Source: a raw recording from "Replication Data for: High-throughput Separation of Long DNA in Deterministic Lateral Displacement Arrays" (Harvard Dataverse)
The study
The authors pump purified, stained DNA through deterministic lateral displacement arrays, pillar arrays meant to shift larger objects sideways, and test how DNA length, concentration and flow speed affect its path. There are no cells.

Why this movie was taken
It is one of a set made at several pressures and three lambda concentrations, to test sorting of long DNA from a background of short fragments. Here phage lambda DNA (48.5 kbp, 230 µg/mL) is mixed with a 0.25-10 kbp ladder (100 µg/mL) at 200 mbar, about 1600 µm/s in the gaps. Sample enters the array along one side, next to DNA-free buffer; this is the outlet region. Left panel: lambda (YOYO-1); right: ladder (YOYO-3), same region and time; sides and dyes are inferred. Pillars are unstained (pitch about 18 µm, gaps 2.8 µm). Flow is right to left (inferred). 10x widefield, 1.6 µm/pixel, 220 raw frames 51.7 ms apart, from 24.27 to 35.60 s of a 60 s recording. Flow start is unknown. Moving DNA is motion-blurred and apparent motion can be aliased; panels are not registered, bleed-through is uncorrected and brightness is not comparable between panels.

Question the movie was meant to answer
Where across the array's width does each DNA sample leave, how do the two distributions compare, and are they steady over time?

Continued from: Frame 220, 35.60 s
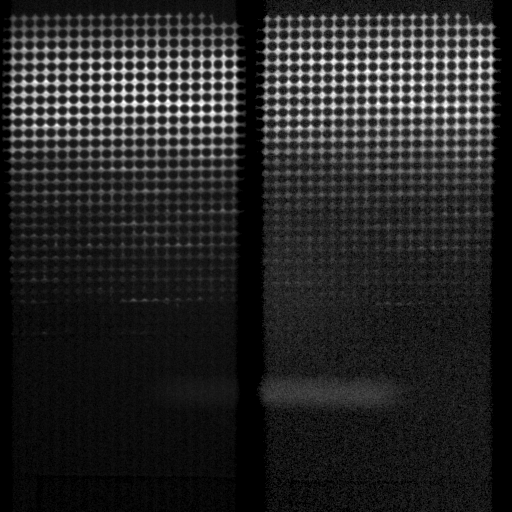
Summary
Pumped DNA without cells runs through pillar lanes, where long, probably entangled lambda coils should be bumped sideways more than short ladder fragments. Lambda instead formed a dense core peaking seven to eight rows from the sample-side edge and a dilute fringe fading out by about row 27 of 30, both overlapping the ladder (24.27 s). The core held its rows for 11 s, many transits of about 0.4 s in the fringe (near 0.9 mm/s) and 0.65 s in the core (near 0.55 mm/s). Its inner edge alternately softened (26.18 s), sharpened (28.46–29.03 s) and softened again (31.31 s); an outward bulge entered at 31.88 s and cleared by 33.06 s. Fringe lambda arrived in parcels that mostly kept to one row. The strongest lane moved outward near 32.24 s and back by 33.06 s without visible lane changes by parcels, so switching probably occurred upstream. Sparse strands ran along the opposite sidewall, slowing and pausing in a few gaps. The array probably sets the paths, while supply or entanglement sets the timing.

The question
Partly. Both populations leave mainly along the sample side. Lambda peaks at rows 7–8, halves near row 13, and is sparse beyond about 25, with a trickle at the far wall. The ladder panel has nearly the same profile except in the first rows, where it is relatively richer (24.27, 28.46, 31.31 and 35.60 s). Its fluctuations track lambda's in step across the core and main fringe, so much of its outer signal is probably bleed-through. The part that does not follow lambda peaks in rows 2–4 and is nearly gone by row 14. That resembles a companion recording with little lambda (3.7 µg/mL, 500 mbar), where ladder peaks at rows 2–3. Lambda is thus probably displaced by about four or five rows, but much still overlaps, so separation is poor. At 1000 mbar the same mixture carries lambda to a peak near row 19. Lambda's average position is steady here, with negligible drift, but its edge and fringe are not (31.88–33.06 s). Uncorrected bleed-through and the lack of an inlet view prevent measuring displacement or purity.

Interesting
First, lambda travels more slowly in the dense core than in the fringe, and neighbouring lanes fluctuate largely independently, despite occasional shared refilling (32.55 s). In other work, concentrated DNA forms device-scale waves in pillar arrays that interfere with this kind of sorting [PMC10893274] and can improve or worsen it [PMC10603618]. No such large ordered wave is visible here. Confidence: high for pulses and the speed difference, low for cause. Test by imaging inlet to outlet with tracer beads while varying lambda concentration and pressure.

Second, lambda bodies travel far beyond the main fringe (24.27, 33.06, 35.60 s); some reach the wall row, some creep at about 0.2 mm/s, and several halt at the same few gaps. They could be entangled bundles, or multimers joined by lambda's cohesive ends, hooking on particular pillars. Confidence: moderate for large assemblies and hooking, low for joining. Heat and rapidly cool lambda before loading, and image those pillars at higher magnification.

Third, in the first row lambda is only about a quarter of its peak, whereas ladder is nearly half of its own. This points to slight displacement of lambda from the edge. Confidence: moderate. Compare bleed-corrected profiles at inlet and outlet with each DNA alone.

